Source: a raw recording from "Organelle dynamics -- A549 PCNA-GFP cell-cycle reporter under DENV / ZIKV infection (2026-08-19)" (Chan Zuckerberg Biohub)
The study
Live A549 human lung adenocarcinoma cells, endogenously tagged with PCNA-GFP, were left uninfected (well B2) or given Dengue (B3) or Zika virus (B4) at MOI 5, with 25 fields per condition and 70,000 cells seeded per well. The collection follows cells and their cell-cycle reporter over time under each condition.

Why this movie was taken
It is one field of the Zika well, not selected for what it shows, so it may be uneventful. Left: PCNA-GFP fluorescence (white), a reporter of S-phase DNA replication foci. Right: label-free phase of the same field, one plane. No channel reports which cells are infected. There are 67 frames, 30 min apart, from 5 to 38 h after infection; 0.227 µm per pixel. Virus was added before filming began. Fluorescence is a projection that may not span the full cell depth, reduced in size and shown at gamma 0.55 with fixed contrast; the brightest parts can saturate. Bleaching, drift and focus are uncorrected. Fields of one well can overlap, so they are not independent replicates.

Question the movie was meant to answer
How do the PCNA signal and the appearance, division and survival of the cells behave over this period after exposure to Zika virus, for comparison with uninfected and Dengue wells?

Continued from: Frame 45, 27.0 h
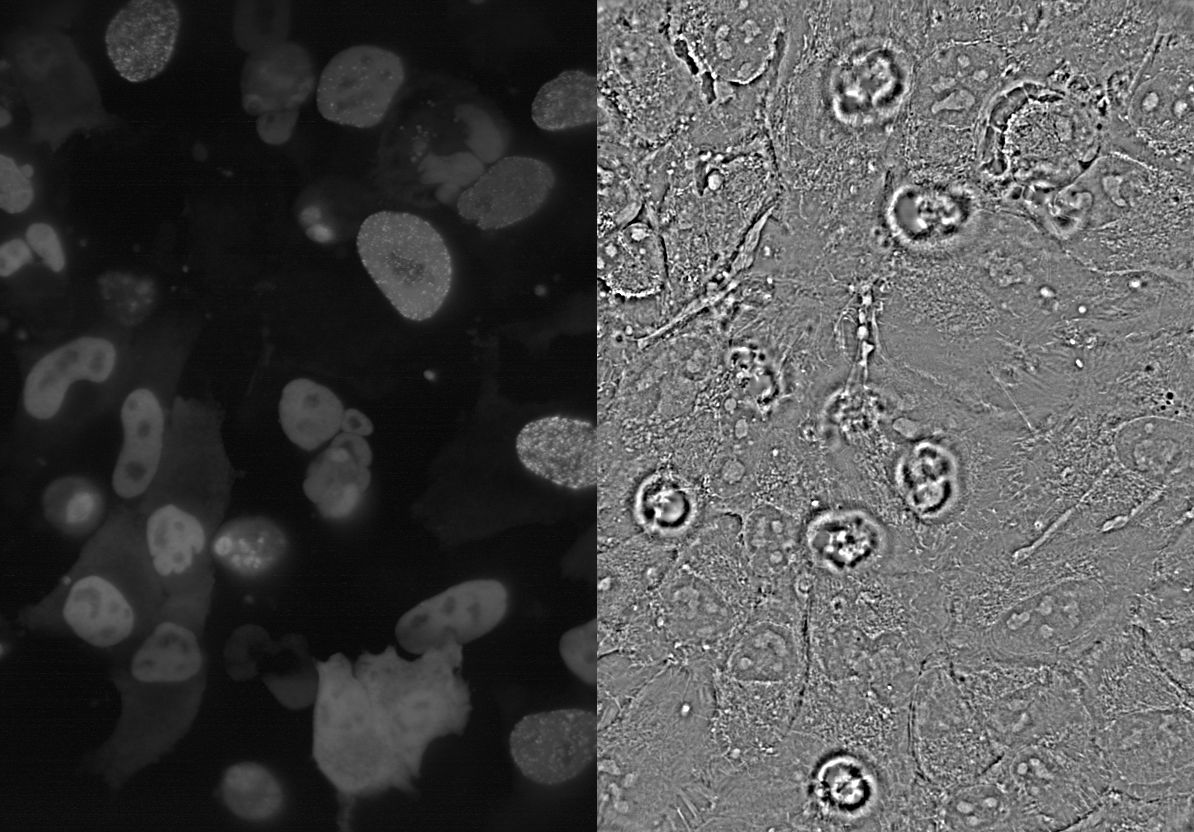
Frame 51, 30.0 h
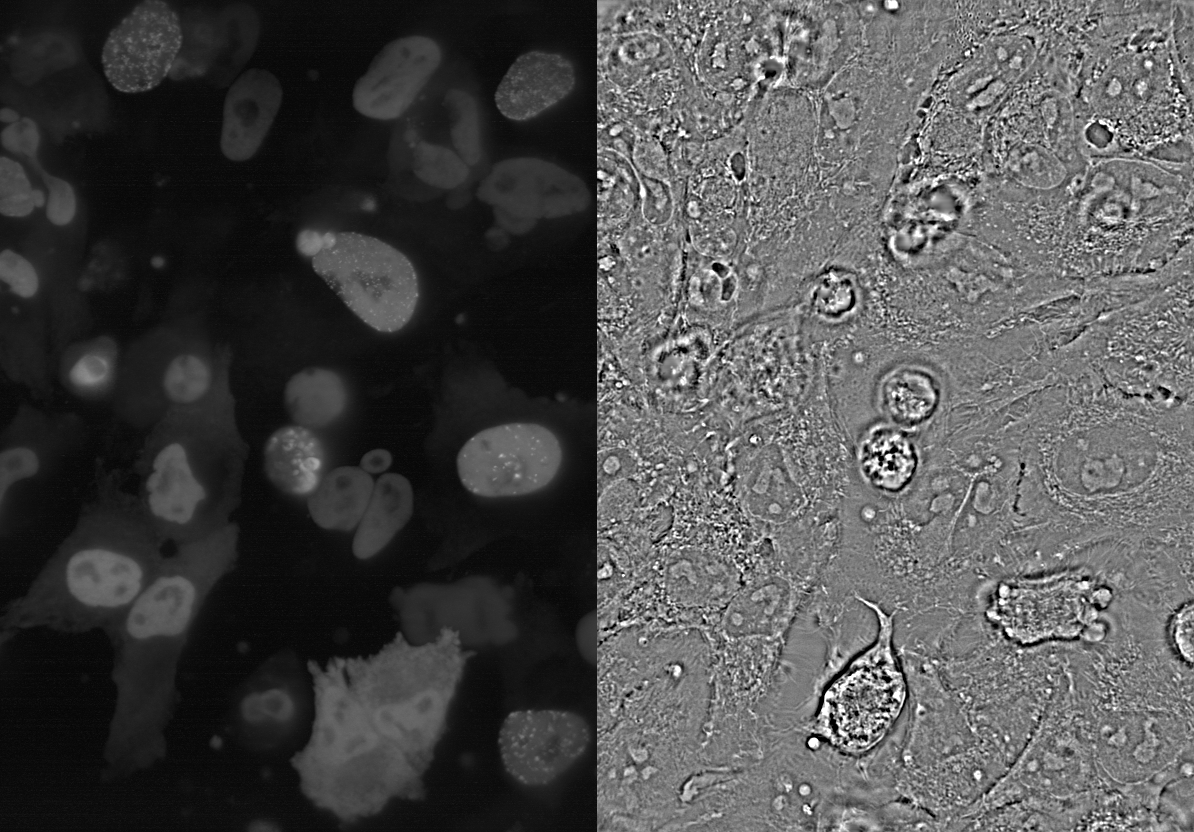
DNA replication still finishes in one cell, while another dies and a third appears unable to complete S. The right-edge nucleus gathers PCNA into coarser, brighter clusters from 28 to 29.5 h, then is almost diffuse by 30 h, so its last heterochromatin has probably been copied after about 13.5 h of S. The large nucleus above has carried foci since 9 h and now keeps only fine ones at its rim and around the nucleolus. It has not passed through the bright-cluster stage, so its replication may be slow or stalled.

A lower-left cell probably dies by apoptosis: its long, smooth nucleus turns beaded as the cell blebs at 28 h and is a small condensed body in a rounded cell by 28.5 h.

The nucleus that left S near 26.5 h stays smooth through 29 h, then its PCNA spreads through the cell by 29.5 h. The cell retracts and blebs by 30 h, so mitosis after about three hours of G2 or apoptosis are both possible. Beside it, a low-PCNA cell contracts into a granular body with a tail, probably dying.

The flat lower-edge pair keeps PCNA in its cytoplasm for a seventh hour. The upper-right clear compartments have nearly gone by 28.5 h, making gaps between cells likelier than vacuoles.

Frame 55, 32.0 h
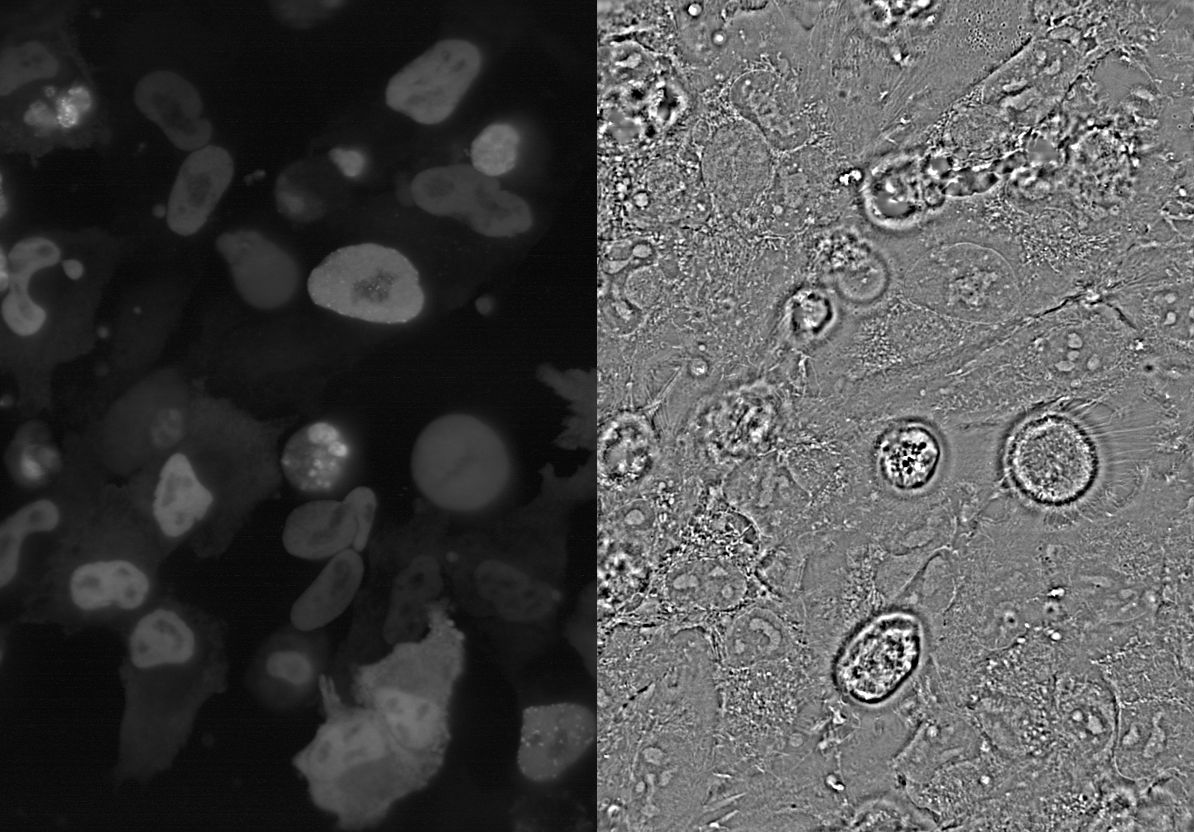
Mitosis and apoptosis now run side by side, and the deaths include cells caught while replicating. The right-hand nucleus that was finishing S phase loses its last PCNA foci by 31 h. By 32 h its cell is a smooth sphere on retraction fibres, with PCNA throughout and a faint darker band, probably the metaphase chromosomes, so G2 lasted only one to two hours. The blebbing post-S cell below it respreads by 30.5 h, and two dim nuclei emerge in its area by 32 h. That favours mitosis with daughters reimporting PCNA over the apoptosis I had left open.

The upper-right cell with paired nuclei breaks into granular blebs at 31 h, its PCNA fading. Beside it, a nucleus full of S-phase foci at 31.5 h is a compact, bright body half an hour later, as in apoptotic condensation. A focal upper-left nucleus probably fragments too. Spread among neighbours would fit infection, but remains unproven.

The flat lower-edge cell retracts, with two nucleus-like regions showing through persistent cytoplasmic PCNA.

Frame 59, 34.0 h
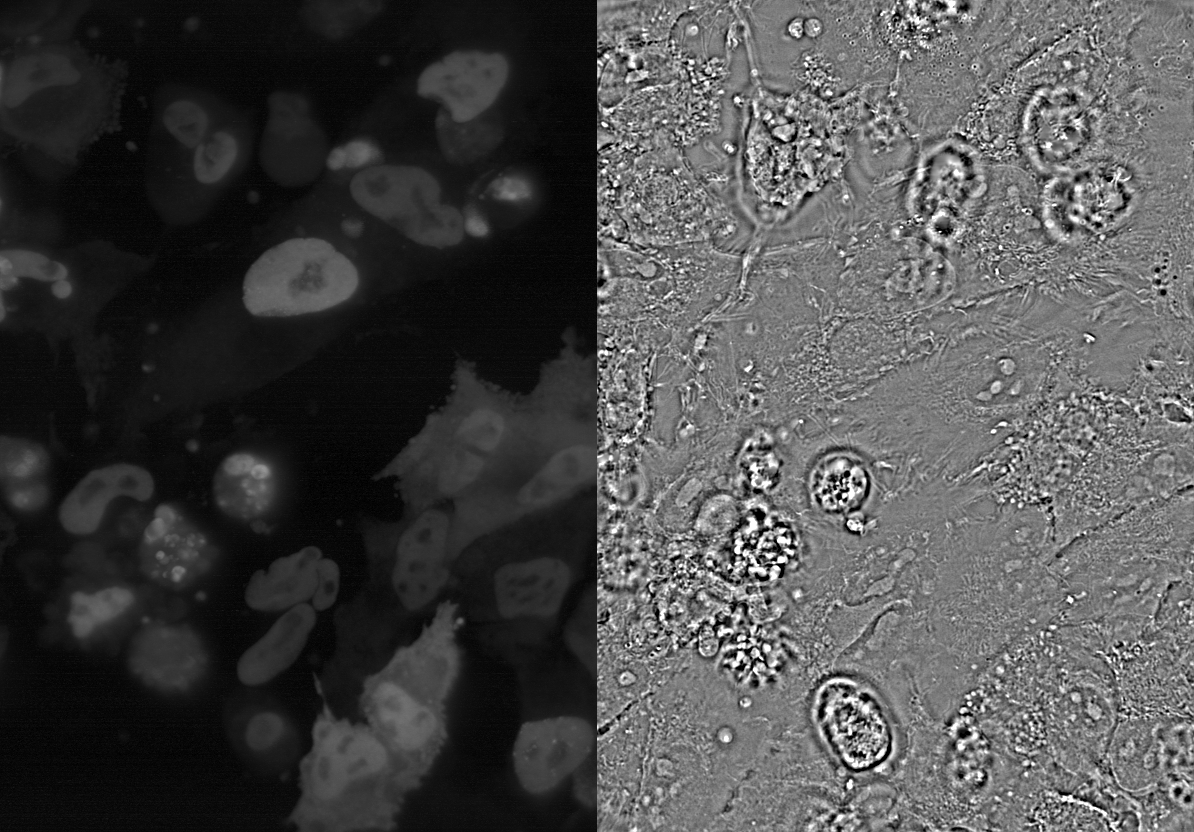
Death now clusters among neighbours while one mitosis still completes. The metaphase cell on the right flattens into a blebbing sheet by 32.5 h. By 33 h it has two lobes, and dim nuclei emerge from 33.5 h as they reimport PCNA, so it probably divided normally.

Two lower-left cells with bright, smooth nuclei become blebbing clusters by 33 h. PCNA breaks into a chain of rounded bodies in one and disperses dimly in the other, both fitting apoptosis; a third neighbour's nucleus turns ragged by 34 h. The condensed upper-right nucleus also fragments, confirming its apoptosis. The paired upper-central nuclei fold and shrink inside a blebbing, retracting cell but remain whole, so it is stressed or dying.

The upper-left corner cell still has PCNA in its cytoplasm around a weak nucleus, at about the level it has held since its nucleus opened at 25.5 h, so this is lasting poor import or retention and not a new leak. Foci fade in the lower-right nucleus and the large bright one, more than 20 h after each gained them. Others here completed S in about 14 h; these two never showed bright late clusters, so replication may have ended slowly or been abandoned. Zika remains a plausible but unproven cause of the deaths.

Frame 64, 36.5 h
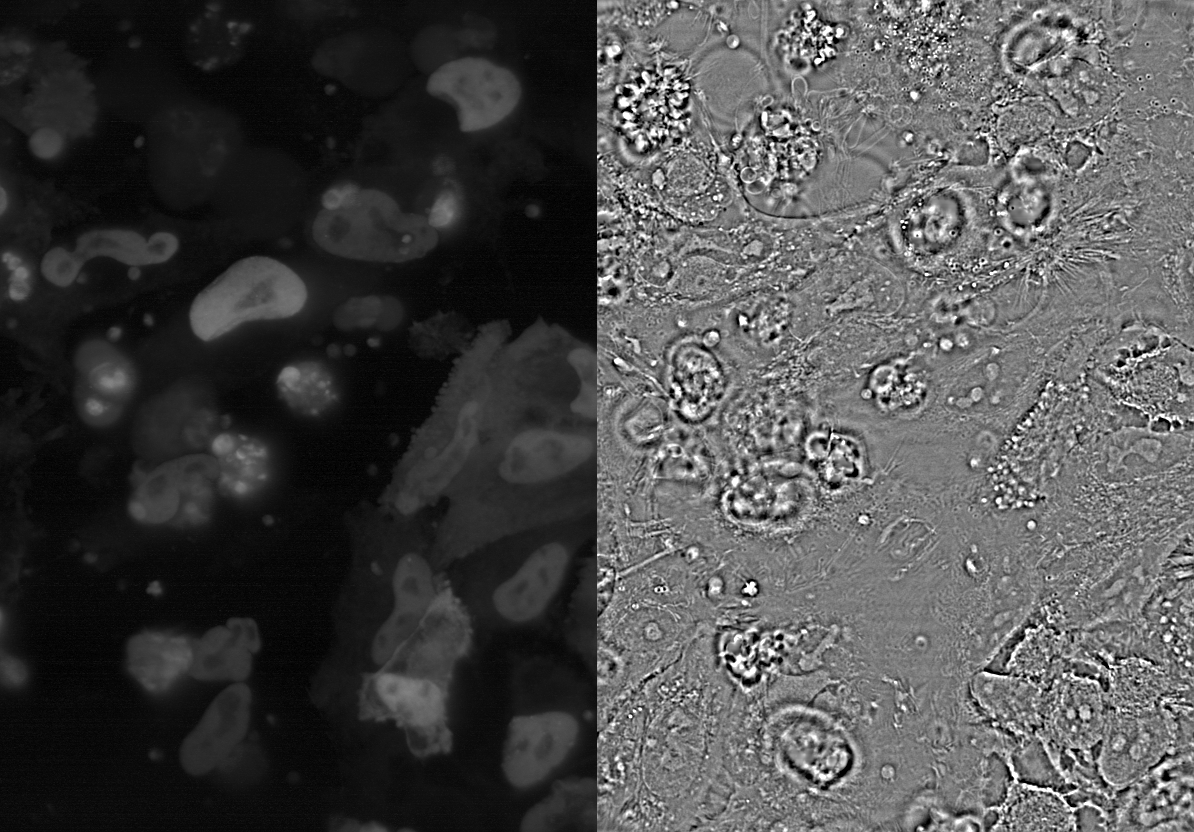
Death now outpaces any division I can see, and some dying cells lose membrane integrity. The paired upper-central nuclei fade by 35.5 h as the blebbing cell swells into large, clear balloons, so PCNA has probably leaked out through failing membranes, in secondary necrosis or another lytic death. In the upper-left corner, the cell with long-standing cytoplasmic PCNA collapses: its nucleus persists through 35.5 h, then the cell is a cluster of vesicles by 36.5 h. The ragged lower-left nucleus breaks up by 34.5 h, confirming apoptosis.

At the lower edge, one nucleus-bearing part contracts into its own blebbing body at 35.5 h while the other stays attached, confirming two separate cells, presumably daughters, one of which is now dying.

The large bright nucleus stays smooth, supporting S-phase exit, but does not enter mitosis. I see no clearly focal survivor, though fine foci could be missed. The right-hand daughter keeps substantial cytoplasmic PCNA, its nucleus about 2.5 times brighter. Daughters in uninfected fields reached about two- to fourfold at this age, so that alone is not a sign of damage. Infection could contribute but remains unmarked.

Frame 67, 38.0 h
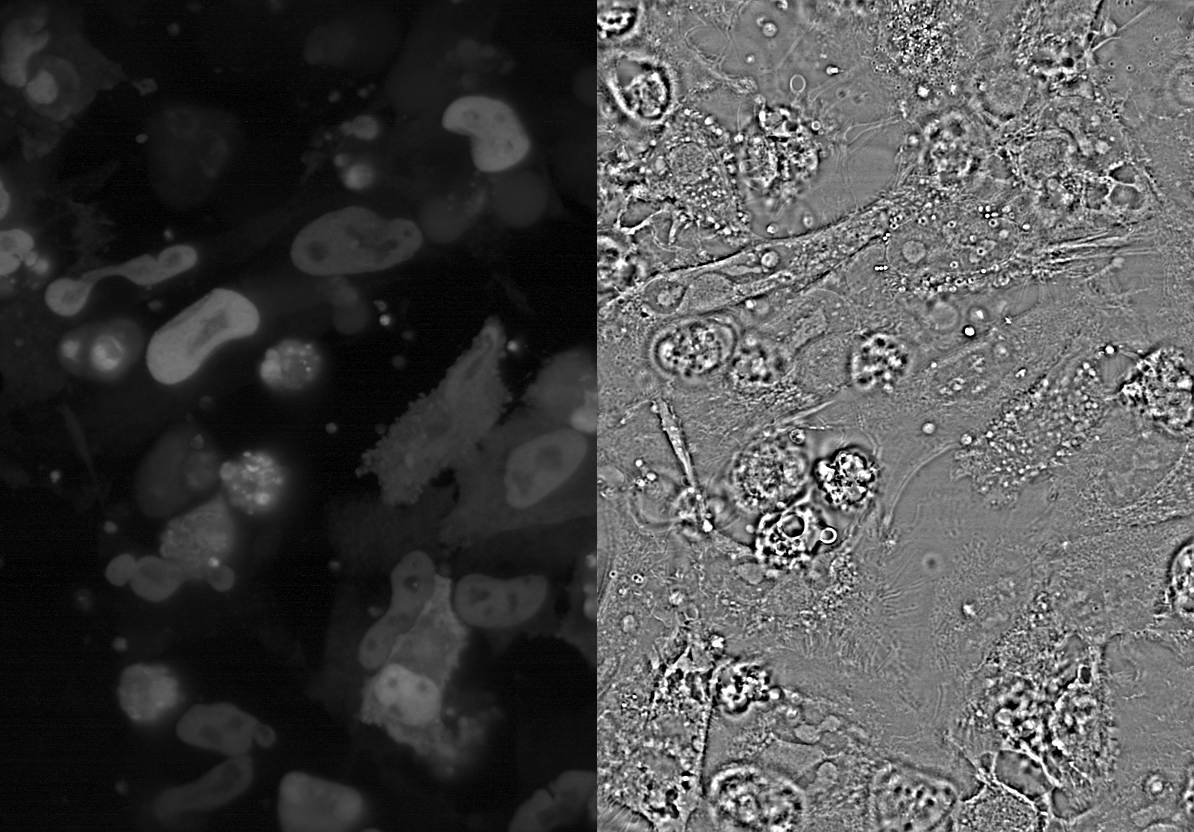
Death and loss of nuclear containment continue to 38 h, with no visible division or clear S-phase foci. A lower-right cell, whose nucleus had stayed focal for some 20 h, loses its smooth, PCNA-bright nucleus between 37.5 and 38 h as it retracts into a bubbly mass against its neighbours, probably early apoptosis. A right-edge cell becomes granular and rounded by 37.5 h, so it is probably dying too. Below it, an elongated daughter of the 32 h mitosis shows a faint nucleus at 36.5 h but only a ragged, PCNA-filled body by 38 h, suggesting failing nuclear retention.

Survivors remain: the large bright nucleus stays smooth without entering mitosis, consistent with a prolonged G2 or G1. The left-hand nucleus with rounded lobes keeps them from 37 h, suggesting deformation or incomplete fragmentation.

Across the movie, early replication and division give way to accumulating death, especially after 23 h. Three uninfected fields of the same experiment show no comparable build-up of corpses and still contain replicating nuclei, so ordinary culture stress or imaging alone is an unlikely explanation. A Zika effect is plausible, but no channel identifies infected cells.

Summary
PCNA-GFP follows each cell through its cycle: clamps gather at replication foci in S phase, disperse when replication ends, and spread through the cell when the nuclear envelope opens. From 5 to 16 h the unsynchronised population cycled without a general block. Sister nuclei born at 5–5.5 h entered S by 11–11.5 h, several nuclei completed S in about 14 h, and G2 typically lasted one to three hours.

Death began near 16.5–17.5 h, when a lower-edge cell collapsed without respreading and an S-phase cell fragmented; another died by 19 h, while several cells divided between 18 and 21 h. Deaths accumulated from 23 h, with shrinkage, blebbing and nuclear fragmentation; some corpses later swelled and lost PCNA, suggesting membrane failure. Replication still finished in single cells near 26.5 and 30–31 h, and the last clear division began at 32 h. Other nuclei departed from the programme: two kept foci for over 20 h without late clusters, and one undivided nucleus regained foci. By 36.5–38 h I saw no division or distinct S-phase foci.

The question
The movie answers this for one field: cycling and division early, overlapping division and death at 17–21 h, mounting death after 23 h, and no evident replication or division by 38 h (compare 11.5, 27 and 38 h). The area that looks blebbed, granular or corpse-like in phase stayed at 6–10% for most of the first 16 h and reached about 43% at 38 h. Some blebbing mitoses are included.

In three uninfected fields it ended at 5–8%, with no comparable corpses in the frames examined and some S-phase nuclei or divisions late. A second Zika field and one Dengue field rose to about 34–35%. The decline therefore goes with exposure to either virus more than with culture or imaging alone. Infection is still unmarked and each condition is one well. In other work, A549 cells with intact RIG-I survived low-dose Zika for six days (PMC7349056), so death at this high dose should not be assumed to be direct viral killing. Bleaching and focus may hide fine foci.

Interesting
1. Some nuclei did not follow S, G2 and mitosis. One lost its S-phase foci by 15 h, never divided, and showed foci again from 20 h. Two others kept foci from 9 and 12.5 h until about 32–33 h. Re-replication, repair or stalled forks could explain this. Confidence in the pattern is fairly high, in the cause low. Test with DNA content, EdU pulses, γH2AX and viral-antigen staining.

2. Some cells kept PCNA in the cytoplasm after the nucleus opened. The lower-edge pair was only about 1.5-fold brighter in the nucleus after six hours and twofold after twelve; an upper-left cell kept cytoplasmic PCNA from 25.5 h until it collapsed near 36.5 h. Uninfected daughters also retained it, reaching about two- to fourfold at four to six hours, so retention itself is not a viral sign. Whether recovery is slower here is uncertain. Test with an NLS reporter and lamin staining across wells.

3. Cells died both with S-phase foci (17, 23 and 32 h) and with smooth nuclei (19, 24, 28, 33 and 38 h). Death may therefore not require one cycle phase, though replicating cells could still be at higher risk. Confidence is fairly high for the mixture, low for relative risk. Score death per cell-hour in each phase across wells, with cleaved caspase-3.

4. Surviving nuclei became bent, lobed or dumbbell-shaped, and one bud at 23.5 h became a separate body by 27 h. Crowding, migration, faulty mitosis or cytoskeletal change could do this. Confidence is moderate that deformity increased, since one lobed nucleus existed at 5 h.

